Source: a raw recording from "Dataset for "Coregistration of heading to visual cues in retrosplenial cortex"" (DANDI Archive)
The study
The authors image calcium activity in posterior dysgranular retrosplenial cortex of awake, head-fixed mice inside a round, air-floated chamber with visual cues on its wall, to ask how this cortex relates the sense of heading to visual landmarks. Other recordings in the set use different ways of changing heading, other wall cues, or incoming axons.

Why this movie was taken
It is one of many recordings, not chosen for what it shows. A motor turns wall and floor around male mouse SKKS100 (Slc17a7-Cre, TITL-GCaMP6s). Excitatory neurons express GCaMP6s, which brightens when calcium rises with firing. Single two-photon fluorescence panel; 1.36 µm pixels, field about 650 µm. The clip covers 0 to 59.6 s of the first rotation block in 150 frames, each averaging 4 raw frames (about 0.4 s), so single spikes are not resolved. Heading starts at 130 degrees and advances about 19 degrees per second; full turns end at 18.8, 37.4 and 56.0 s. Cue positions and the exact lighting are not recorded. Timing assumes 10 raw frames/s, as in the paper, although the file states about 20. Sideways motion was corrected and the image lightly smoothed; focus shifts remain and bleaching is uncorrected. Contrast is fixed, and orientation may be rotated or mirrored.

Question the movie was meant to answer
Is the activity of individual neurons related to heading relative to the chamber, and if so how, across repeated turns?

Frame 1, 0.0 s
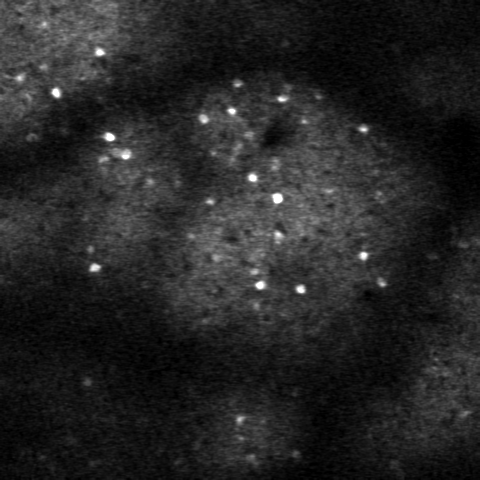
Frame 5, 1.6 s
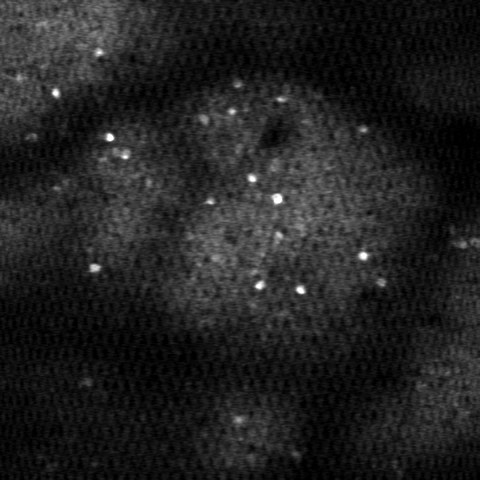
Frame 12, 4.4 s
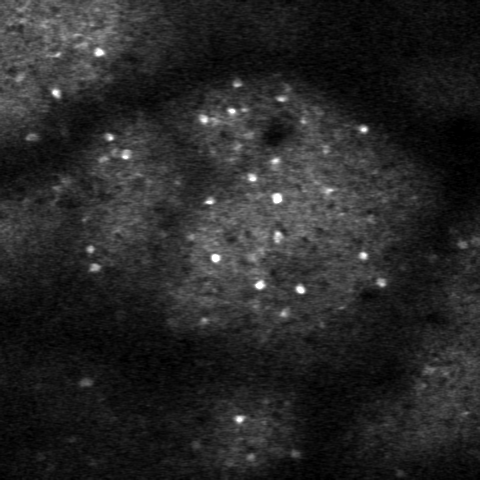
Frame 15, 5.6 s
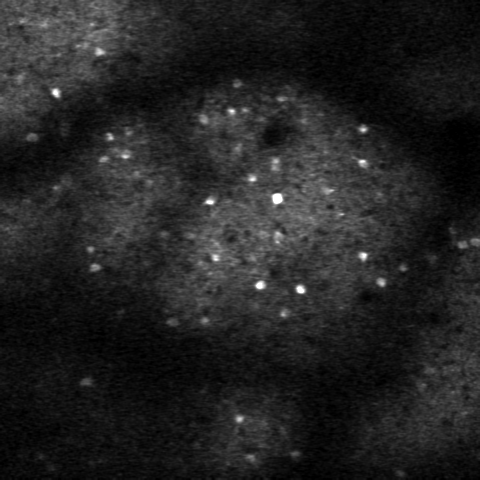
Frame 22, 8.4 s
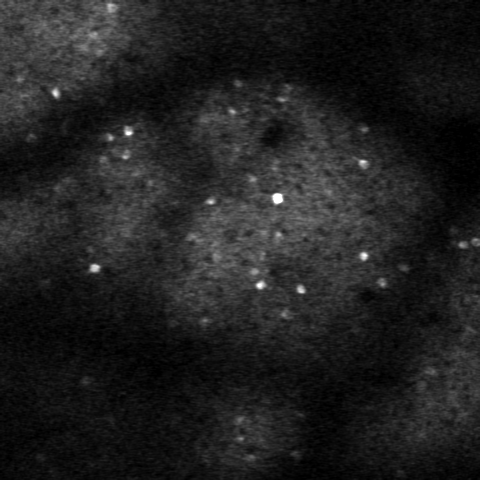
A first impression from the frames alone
Two touching-distance neurons in the left cluster favour roughly opposite parts of the turn. Seen: one cell is strong at 0 to 2, 16 to 19 and 35 to 40 s and weaker near 55.6 s, mostly around 90 to 165 degrees. Its neighbour is bright about 7.2 to 13 s and 47.2 to 52 s, with only a small rise near 30.4 s, all around 270 through 0 to 60 degrees. They overlap at 14 to 17 s. The notes used the first cell as the best candidate but never joined it with the second as a pair. Known: bidirectional and landmark-dominated direction cells have been reported in dysgranular retrosplenial cortex of rats. Inference: adjacent cells might carry opposite headings or inhibit each other through interneurons. The neighbour's second-turn response is weak, so chance is a serious rival.

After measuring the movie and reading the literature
Two neighbouring brain cells sometimes active at opposite headings
Two mouse retrosplenial neurons about 25 micrometres apart brightened at roughly opposite headings in two of three chamber turns, but in the other turn they tended to rise and fall together, and the overall pattern is no stronger than chance alignment could give.

The claim that survives is narrow: one pair of neurons was active at roughly opposite headings in 2 of 3 turns of one movie. The deciding tests, later turns and reverse rotation of the same cells, could not be run. Those that could be run did not separate the pair from chance.

The cells are distinct. Their centres lie 25 µm apart with a quiet gap between them, so they are neighbours but not touching. Stable centroids, weak focus correlations, rank correlations insensitive to clipping, and signals taken without background subtraction all leave the traces unchanged in character. Leakage, motion or contrast did not make the pattern. A three-turn excerpt could: two slow traces can oppose each other twice by luck.

Cell A peaks near 120 to 145 degrees in each turn, at about half strength near 56 s. Its evidence for tuning is borderline (p 0.04 to 0.06, uncorrected). Cell B is strong from about 260 through 30 degrees in turns 1 and 3, with only a small bump there in turn 2. It is not reliable (p = 0.55).

Opposition appears in turns 1 and 3 (r = -0.67, -0.60) and reverses in turn 2 (+0.36). Whole-clip r is -0.17 (p = 0.25). Sliding B randomly within each turn gives opposition in at least two turns 7.6% of the time. Among bright pairs of this field, 27% are at least as anticorrelated over the clip.

One measurement goes against my reading. Across six movies and 400 close pairs, 21 meet the two-of-three criterion when a local background ring is subtracted, where shuffling predicts 9.7. Without the ring it is 14 against 9.9 (p = 0.13), and on average tuning the excess reverses (35 against 55.2). The ring can create opposition between neighbours and shared neuropil can hide it, so this stays open.

In another movie of the same patch the pair did not visibly repeat, but the focal plane differs and identities are uncertain.

Mutual inhibition is an untested idea. The cells rise together near 6.8, 17 and 30.4 s, although shared brightness changes weaken that argument, and the 0.4 s frames are too slow to test it.

The nearest paper, the source itself, reports preferred headings covering the full circle, so opposite preferences within a field are expected. I found no neighbour analysis in the passages searched. The bidirectional cells the first reader mentions are single cells with two directions.

Most likely, a plausible heading cell lies beside an irregular cell that was active half a turn away twice. Two genuinely opposite heading cells, placed at random, remain possible at about 18%.

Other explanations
1. Two genuinely heading-tuned cells with roughly opposite preferences, placed at random and not interacting (about 18%). For: A 3 of 3 turns, B 2 of 3 plus a small bump. Against: B's null p = 0.55; B silent for two turns at its matched place in rec_16005708, where plane and identity are uncertain.

2. Local push-pull arrangement of neighbours (about 4%). For: annulus-subtracted excess, 21 of 400 vs 9.7 expected and 50 of 400 vs 34.6; 11 of the 21 come from one movie. Against: the excess disappears or reverses without the annulus. Annulus subtraction can create anticorrelation between neighbours, while leaving neuropil in can hide it, so neither version settles the question.

3. Mutual inhibition through interneurons (about 2%). Against, weakly: the two rise together near 6.8, 17 and 30.4 s, increments correlate +0.12 although both follow global brightness (0.31, 0.36), and events are uncorrelated. At 0.4 s a frame with GCaMP6s it cannot be tested directly.

4. Footprint bleed, motion, focus or clipping (about 1%). Against: quiet gap, stable centroids, weak focus correlation, same result by ranks and without annulus.

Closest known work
Nearest: PMC10082791 (opened, passages). Same data set; headings tile the circle. No pair or distance analysis found. What is left as new here is only one non-significant pair, so effectively nothing.

PMC8851479 (opened, passages): head-direction, border and object-vector cells intermingle in mouse medial entorhinal cortex. Different area; about cell classes, not opposite angles.

PMC7438634 (opened, passages): caudal retrosplenial cortex shows a broad range of visual position preferences with retinotopic order in a 400 µm field, and neighbouring cells with opposite locomotion effects. Not heading.

PMC6055052 (opened, passages): model describing bidirectional cells of Jacob et al. 2017, one cell with two opposite directions. Here there are two cells.

PMC5524997 (opened, passages): lateral inhibition through Martinotti cells in mouse presubiculum, slice and model; different area.

PMC8970296 (opened, passages): direction-modulated cells spread over visual cortex; no opposed pair in passages read.

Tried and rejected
Repeat in rec_16005708: the same field was recognised by registration, but the plane differs. At A's place the soma differs in shape and is not tuned near 130 deg; B's place is silent for two turns and active after about 50 s. Positive control: 45 position-matched cells have median tuning correlation 0.29 at zero heading offset, against 0.24 at best for other offsets; the mean is 0.19 at zero, 0.22 at 340 and -0.25 at 240 deg. So the maximum lies near, not exactly at, zero: modest evidence for a shared heading frame.

Preferred-direction differences among reliable near pairs: failed, since only 4 to 10 cells per movie passed and no near pair existed. Single-cell reliability in the main movie: 7.3% of 137 at p < 0.05, near chance, so three turns are underpowered and A may itself be a false positive.

Pooled near-pair test: sign depends on background treatment; not accepted either way. My earlier statement that near pairs are about as often opposed as far ones is narrowed accordingly: with the annulus, near exceeds far on mean tuning in 4 of 6 movies.

Processing: averaging of 4 frames and the slow indicator broaden and delay responses and blur fast interaction; clipping flattens peaks (ranks agree); choosing a three-turn excerpt could easily produce an apparent opposition by chance; optical depth blur is a limited risk given the quiet gap.

